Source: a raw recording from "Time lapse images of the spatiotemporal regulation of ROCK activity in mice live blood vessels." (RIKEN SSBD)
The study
Subcutaneous arterioles of living mice were filmed by two-photon microscopy before and after focal laser ablation, a model of vasospasm. The collection covers FRET sensors for ROCK, ERK or PKA, or a calcium sensor, some with drugs.

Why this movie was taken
It is one of several calcium recordings; no drug is listed. R-GECO1 and hyBRET-ERK are switched on in smooth muscle (Tagln-Cre). Top: magenta, R-GECO1 (outside muscle perhaps tdKeima or autofluorescence); green, reference (hyBRET-ERK plus collagen-like fibres). Channel identities are inferred. Bottom: magenta/green ratio over baseline, blue 0.5, cyan 1, green 1.5, yellow 2, red 2.5 (higher = more calcium), dimmed where signal is weak; unreliable in burned tissue and flowing blood. One optical plane, 179 x 89 µm, 134 frames 1.13 s apart, 0 to 150 s. Frames 1-25 are baseline; 26-34 are black (no images). Ablation is inferred to fall in this gap; imaging resumes at frame 35 (39 s). Saved target: 50% across, 52% down the field. Each frame averages two raw frames, smoothed, without motion or focus correction; small ratio shifts may be focus changes.

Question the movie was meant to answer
Do smooth-muscle calcium signal and vessel shape differ after ablation, and if so where and for how long?

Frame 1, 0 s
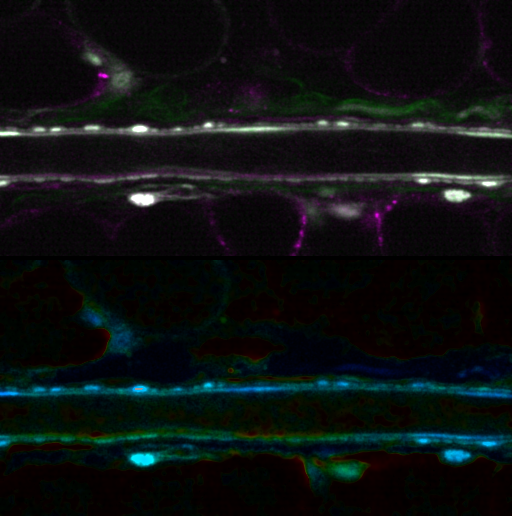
The system is a small arteriole running lengthwise through subcutaneous fat, its blood-filled lumen lying between two walls. Smooth muscle cells in such a vessel wrap around the tube, so the optical plane cuts them across and they appear as a single row of reporter-bearing beads along each wall. Inside the beads runs a thin inner layer. In places it carries both reporters and thickens into lengthwise spindles, one about 20 µm long at the saved target, so it is probably not elastic lamina alone; its cells, perhaps endothelial, are unidentified. Adipocytes crowd around the vessel as large dark lipid spaces with thin rims, collagen-like fibres line one side, and a few labelled cells sit outside the wall, one with fine processes. They may be pericytes, but smooth-muscle Cre lines of this kind also mark fibroblasts and macrophages, at least in the heart (PMC9263136).

In arterioles generally, a rise in muscle calcium activates myosin light-chain kinase through calmodulin, while ROCK restrains myosin phosphatase; together they set tone and lumen width. Focal injury will test whether this muscle raises calcium and narrows the vessel. The saved target falls on the wall beside the collagen-rich strip, near mid-length.

For now the vessel looks open and evenly calibrated, roughly 15 µm between walls, with no local constriction. R-GECO1 ratio sits near baseline along the muscle. The opposite wall reads somewhat higher, but one frame cannot separate real calcium activity from a slight focus difference or weak signal.

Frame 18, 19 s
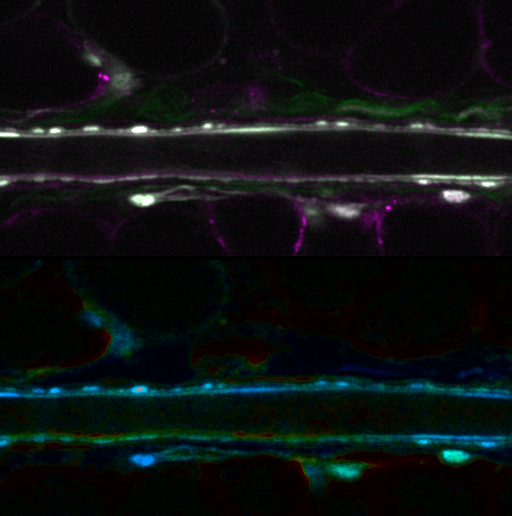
The arteriole's muscle stays quiet and its tone steady, while the labelled cells outside its wall are active on their own schedules. Both walls keep their ratio and the lumen its width, so no calcium wave or constriction precedes injury. The higher reading along the wall opposite the collagen strip persists throughout, which fits a standing difference in signal or background better than a passing calcium rise.

The perivascular cells differ. The one near the right end rises by about 9 s, falls by 12 s, then is higher again at 16 and 19 s. The cell with fine processes starts raised and drops within 3 s; at 12 s its processes briefly brighten while its body stays low. These changes are not synchronous and the nearby wall does not follow, which argues against a shared focus shift. They are probably spontaneous calcium transients, perhaps store release or channel entry in pericyte-like cells. Later activity there cannot automatically be credited to injury.

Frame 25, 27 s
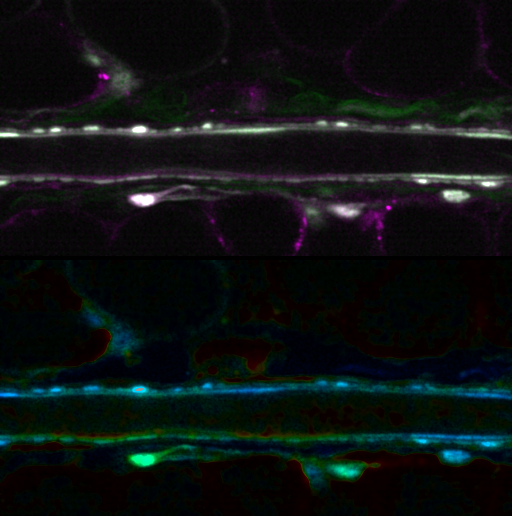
The perivascular cells keep firing calcium transients independently of the arteriole's muscle. The right-end cell stays raised to 20 s, drops by 21 s and remains low. The cell with fine processes is quiet until 26 s, then its R-GECO1 ratio climbs from about 0.8, its own resting level, to about 1.2 in one sampling step, the body and proximal processes together. That abrupt onset fits rapid store release or channel opening, which this reporter cannot distinguish. Its earlier raised start suggests repeated transients. The cell between them rises modestly at 23 s, dips by 26 s and brightens again at 27 s, alongside the processed cell. One coincidence does not show coupling, and the right-end cell does not join in.

Neither wall follows these rises and the lumen keeps its width, so they do not visibly alter muscle calcium or tone here. This is the last baseline image: the processed cell enters the gap already raised, so its calcium just afterwards cannot be read as a pure injury response.

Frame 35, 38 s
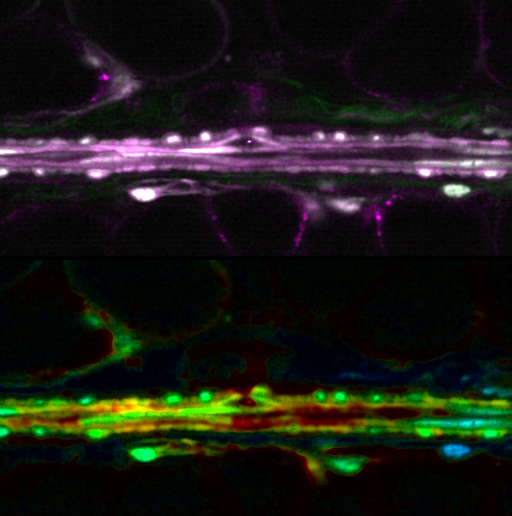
The arteriole's muscle has raised its calcium and clamped down along essentially the whole visible length, all within the unseen 11 s gap that probably contained the ablation. R-GECO1 ratio climbs from about 0.9-1 to 1.4-1.9 in most of the wall, and from 1.4 to about 1.8 where the opposite wall already read high; the outermost right end responds least. Outer width falls by more than a third, from about 20 to 12-14 µm, and the lumen is nearly filled by lengthwise folds, with only a slit left to the right of mid-length. Both walls move inward and neighbouring cells follow, which supports real constriction, though a plane grazing the wall could exaggerate closure.

At mid-length, the wall beside the collagen strip bulges around a small dark gap, probably the lesion; its extreme ratio is not trustworthy. Response far beyond it suggests conducted depolarization or released agonists, but the gap hides any wave.

Perivascular responses are selective: fine processes and several other cells rise, while the right-end cell stays low. The folds run lengthwise and also read high, so some are probably the reporter-bearing inner layer thrown into pleats, with overlapping muscle possibly contributing.

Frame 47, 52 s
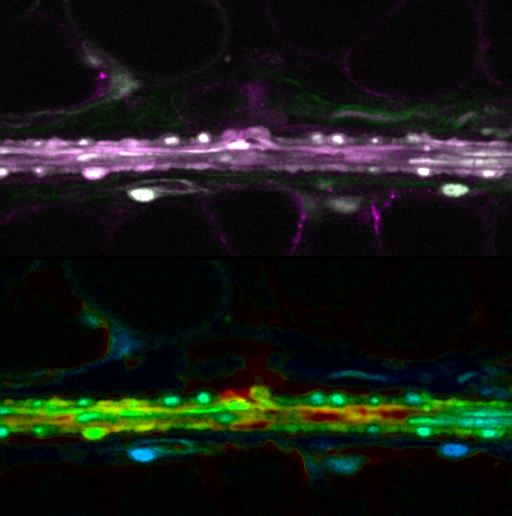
The arteriole's muscle holds its contraction, and the wall closes over the injury. Outer width barely changes after the initial clamp, while the remaining lumen slit right of mid-length largely fills with reporter-bearing folds by about 43 s. The muscle's R-GECO1 ratio eases only modestly, to about 1.2-1.7, still lower toward the right end. Sustained calcium entry, probably with ROCK-limited myosin phosphatase, could maintain this tone, though ROCK is not measured here.

The dark gap at the lesion has mostly closed by 41 s, leaving only a thin oblique slit, so it was a short-lived cavity, not a lasting hole. Rounded swellings then build on the outer wall, perhaps blebs or hypercontracted, damaged muscle cells; their high ratio remains unreliable. A bright elongated inner body extends into the site within seconds. A similar spindle lay on this stretch before injury, so it is more likely pulled by wall deformation or shifted into the plane than migrating.

The perivascular calcium rises mostly fade: the cell with fine processes is back at its quiet pre-injury level by 43 s, its neighbour declines unevenly, the right-end cell flickers only briefly, and an outlying cell flashes at 51 s. Their calcium therefore does not track the muscle's prolonged response.

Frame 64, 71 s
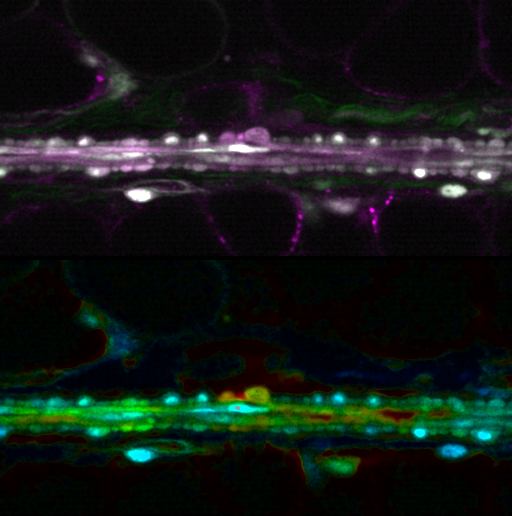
The arteriole's muscle is bringing its calcium down while staying contracted. R-GECO1 ratio drifts from about 1.2-1.7 to 1.1-1.3 along most of the wall, so nearly two-thirds of the rise seen at 38 s is gone, with the inner folds on the left slower to fall, yet outer width barely changes. Extrusion or reuptake probably now exceeds calcium entry, while slowly dephosphorylating myosin, latch-like crossbridges or ROCK-dependent sensitization could hold force; this movie cannot choose among them. Toward the right end the lengthwise folds dim and the muscle beads become more distinct, while the two inner lines sit only about 0.5 µm farther apart. That may be the very start of relaxation, but a small focus shift could look the same.

At the lesion, the irregular swellings round into smooth globes, the largest about 8-9 µm across, which fits membrane blebs or a swollen, damaged cell better than organized contraction.

Perivascular transients resume: the cell with fine processes peaks at 61 and again at 68 s, when the right-end cell flashes briefly and their neighbour rises too, and an outlying cell fires repeatedly between 59 and 70 s. The muscle keeps falling throughout, so these cells still do not visibly drive it.

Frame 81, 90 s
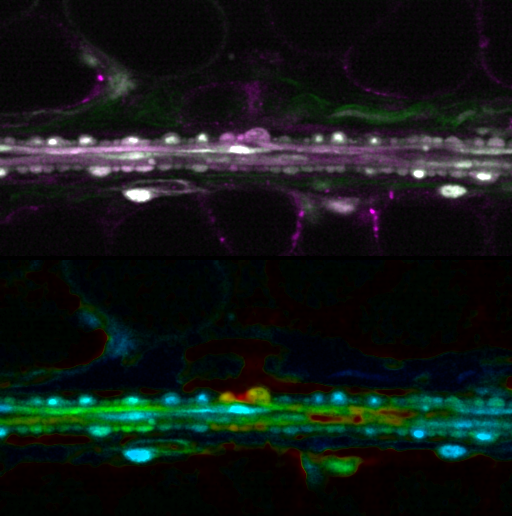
The arteriole's muscle remains contracted while its calcium keeps falling. By 90 s many muscle beads in both walls read about 1-1.2, with roughly a quarter of the rise seen at 38 s remaining and the left inner folds higher still, yet outer width is essentially unchanged. The growing separation between calcium and diameter strengthens the case for force held by calcium sensitization or slowly cycling crossbridges, although passive slowness to re-expand, perhaps from poor flow and pressure, is also possible. Bright folds still fill much of the core, though at the right end the two inner lines have crept from about 3.5 to 4.5 µm apart.

Just left of the lesion, muscle brightens at 83-85 s in both walls at the same axial level and is nearly back down by 87 s, while most neighbours change little. One encircling cell cut twice, or two coupled neighbours, would give this paired transient; it produces no visible narrowing. The lesion's globes barely change, so swelling there has plateaued.

Perivascular firing is still mostly unsynchronized: the cell with fine processes rises at 74 s. But at 80-81 s the right-end cell and another cell on the opposite, collagen side jump together, then decay by about 89-90 s. That single coincidence could be chance or a shared signal, and neither moves the wall.

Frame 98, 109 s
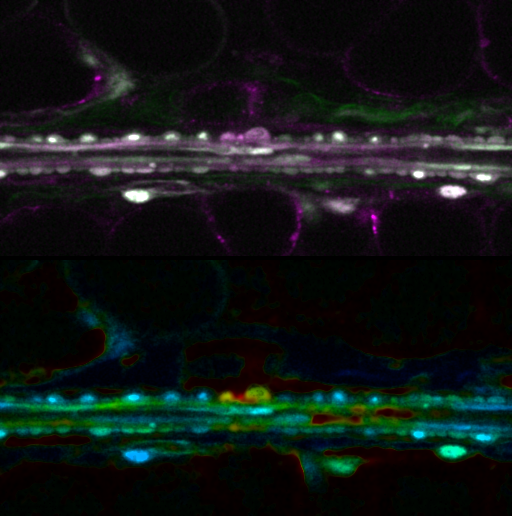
The arteriole begins relaxing slightly, now that muscle calcium has returned to near baseline. Most wall beads read about 1 and some 15-20% of the rise seen at 38 s remains; the inner folds also decline, with the left stretch still highest. A dark cleft first parts the packed folds left of the lesion at about 97 s, and by 103 s it separates upper and lower sets over much of that stretch. The inner lines at the right end step apart from about 5 to 7 µm between 103 and 106 s, then hold. By 109 s the walls are perhaps 1-2 µm farther apart, though still clearly narrower than before injury. Falling force as myosin is dephosphorylated, or returning pressure, could begin this opening; a small focus shift could contribute.

The bright inner body beneath the lesion also dims and stretches between 99 and 103 s, its brightest part ending about 3 µm to the right by 109 s. That is too fast for crawling, so refolding of the inner layer, flow or a changed plane is likelier. The lesion's globes persist without clear growth.

Perivascular cells remain independent: the right-end cell rises modestly at 104 s and jumps between 108 and 109 s, while the body of the cell with fine processes settles to its quiet pre-injury level.

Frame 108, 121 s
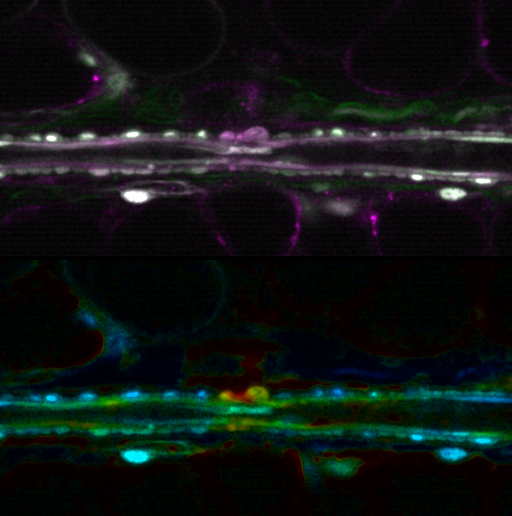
The arteriole now reopens broadly, and the injured segment lags behind. The already parted inner lines at the right end hold about 7 µm apart until 113 s, then reach 10 µm by 115 s and 12 µm by 121 s, leaving a broad dark lumen. The stretch just right of the lesion follows over the next few seconds, and the left, though its folds had parted earlier, widens less. Wall-to-wall distance near the right end recovers from about 12.5 to 15-16 µm. The walls move apart and the right-end perivascular cell shifts outward, supporting real dilation over a focus change alone. Muscle calcium was already near baseline and drops by only about 0.1 or less, so this fast phase probably reflects returning pressure inflating a vessel whose force had been decaying, though flow is not measured.

Beneath the globes, inner layers and the bright body still protrude, pinching the lumen to a few micrometres. Local contracture, swelling or adherent material could cause this waist. At 118-120 s the body fades and the globes look speckled, but both are back at 121 s, so the wound is probably swinging through the plane.

The right-end perivascular cell's transient ends by 112 s and only a small flicker, at 114 s, accompanies the opening, while the cell with fine processes stays slightly above rest; neither shows control of dilation.

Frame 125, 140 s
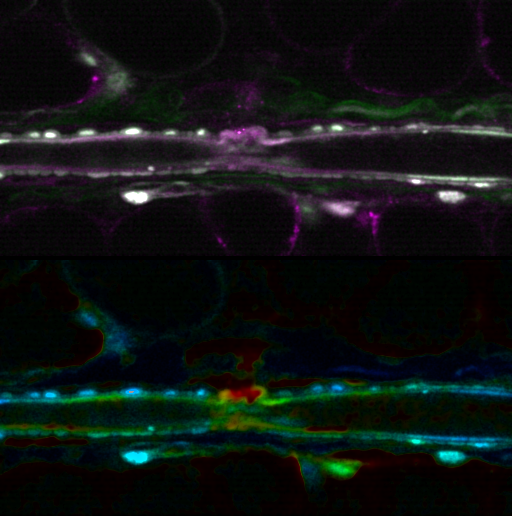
The arteriole keeps relaxing away from the injury, while the injured segment stays narrow, giving an hourglass shape. The walls part by about 1.5-2 µm on the left and 4 µm toward the right end, where the inner lines regain their pre-injury spacing of 15 µm by about 130 s and continue outward; the inner folds flatten against the walls. Most muscle beads read close to their own pre-injury level, so low calcium and declining myosin activation probably let pressure re-expand the tube.

The lesion's look keeps flickering. Its globes turn irregular and speckled and the bright inner body fades at 123-124 s, sharpens partly within seconds, then fades again, with an overall dimming. Such reversals fit tissue moving in and out of the plane as the wall stretches better than one rupture, though blebs may also be deforming. The waist persists as the body dims. Hazy material nearly bridges the lumen, perhaps infolded damaged wall or an adherent platelet plug, which this labelling cannot distinguish.

Perivascular activity remains mostly unsynchronized: fine processes rise around 127-132 s as their cell body dims, an outlying cell flashes at 133 s, the processed cell's body fires at 136-139 s, and the middle cell climbs by 140 s. The wall's steady widening follows none of them.

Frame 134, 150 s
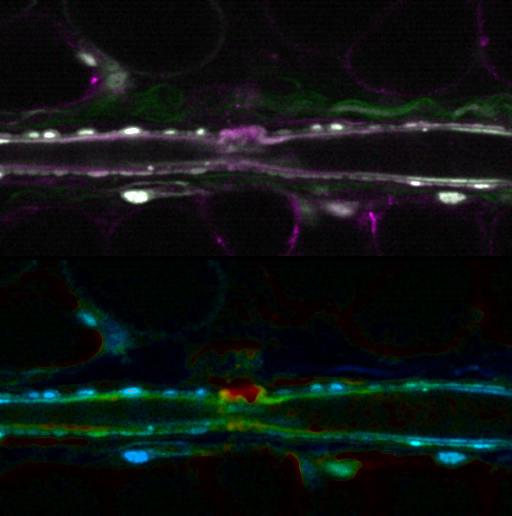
The arteriole has reopened fully only at its right end, and the injured segment stays constricted to the end. The right end widens by another 1-1.5 µm, reaching and slightly exceeding its pre-injury calibre (inner lines about 18 µm apart, against 15 before injury), though part of the excess could be a plane shift. The stretch just right of the lesion stays about 2 µm short in outer width, and the left hardly changes at about 16 of its original 20 µm. Muscle beads away from the wound hold near their own pre-injury ratio, so the remaining waist is not matched by raised calcium in neighbouring muscle. Local contracture, stiff damaged wall or adherent material probably holds it; the wound's own ratio cannot decide.

A thin dark channel shows through the waist and grows somewhat darker from 140 to 150 s, but the haze there and the lesion's texture still fluctuate within a few seconds, so slow clearing is possible but not established.

The middle perivascular cell's calcium fluctuates and ends lower, the body of the cell with fine processes fires again at 145 s, and an outlying cell brightens at 147-149 s, again without matching wall movement. Here the muscle calcium response is widespread but transient; the tightest lasting deformation is local.

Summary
Smooth muscle wrapped around this arteriole sets its calibre. In such vessels, calcium activates myosin light-chain kinase, and ROCK prolongs force by restraining myosin phosphatase. Through 27 s the muscle stayed quiet and the lumen open, while perivascular, possibly pericyte-like cells fired calcium transients independently.

By 38 s, after the unseen gap, R-GECO1 ratio had risen from about 0.9-1 to 1.4-1.9 along nearly the whole visible wall, least at the right end. Outer width had fallen by more than a third, and folds filled the lumen. A small cavity at the probable lesion mostly closed by 41 s, and swellings there rounded into bleb-like globes by 71 s.

About three-quarters of the muscle's ratio rise was gone by 90 s and 80-85% by 109 s, while the vessel stayed narrow. Relaxation crept in first: folds left of the lesion parted at about 97 s, and the right end's inner lines eased apart to 7 µm by 106 s. A fast phase then began at the right end at 113-115 s. At 150 s the right end had reached or slightly passed its starting calibre, the left was still about a fifth narrower, and the injured segment remained a tight waist.

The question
Partly answered. Calcium and shape both differ clearly before (0-27 s) and after (from 38 s) the presumed ablation. Muscle calcium rose in both walls along nearly the whole visible length and neared baseline about a minute later. Constriction was equally widespread but outlasted it, easing mainly after 113 s (compare 38, 71, 121 and 150 s). At the wound, narrowing and disrupted wall persisted to the end.

The inner layer beside the wound still reads high at 150 s, but its cell identity is uncertain. The gap hides onset and spread, the wound's ratio is unreliable, and one plane with possible focus shifts and no sham ablation limit attribution. Three companion vessels also narrowed widely with raised ratio and then reopened to varying degrees, so the pattern is not peculiar to this one.

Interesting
1. Width stayed near its minimum while muscle calcium lost roughly three-quarters of its rise (38-90 s). Force may persist through ROCK-dependent sensitization or latch-like crossbridges, or low pressure may have delayed re-expansion. The mismatch is fairly certain, its cause is not. Test with a ROCK inhibitor given after constriction, ROCK FRET imaging, and simultaneous flow measurement.

2. The right end opened in steps: a slow creep, a jump to 7 µm at 103-106 s, a pause, then rapid widening from 113 s that regained the pre-injury 15 µm by about 130 s and overshot. Calcium fell little further. Returning pressure may have reinflated a weakening vessel; the waist or an upstream block could set the timing. I am moderately confident of real dilation, because walls and a neighbouring cell moved outward, but flow is a guess. Test with plasma dye, labelled platelets and fast volumetric imaging.

3. Perivascular cells fired mostly out of step before and after injury without visible wall movement; two on opposite sides of the right end rose together once, at 80-81 s. They may be a mural population with separate excitability, or fibroblasts or macrophages, which a related Cre line marks in the heart (PMC9263136). I am fairly confident of the general asynchrony, less so of their identity or lack of influence. Test with pericyte markers, long baselines, and selective stimulation or silencing.

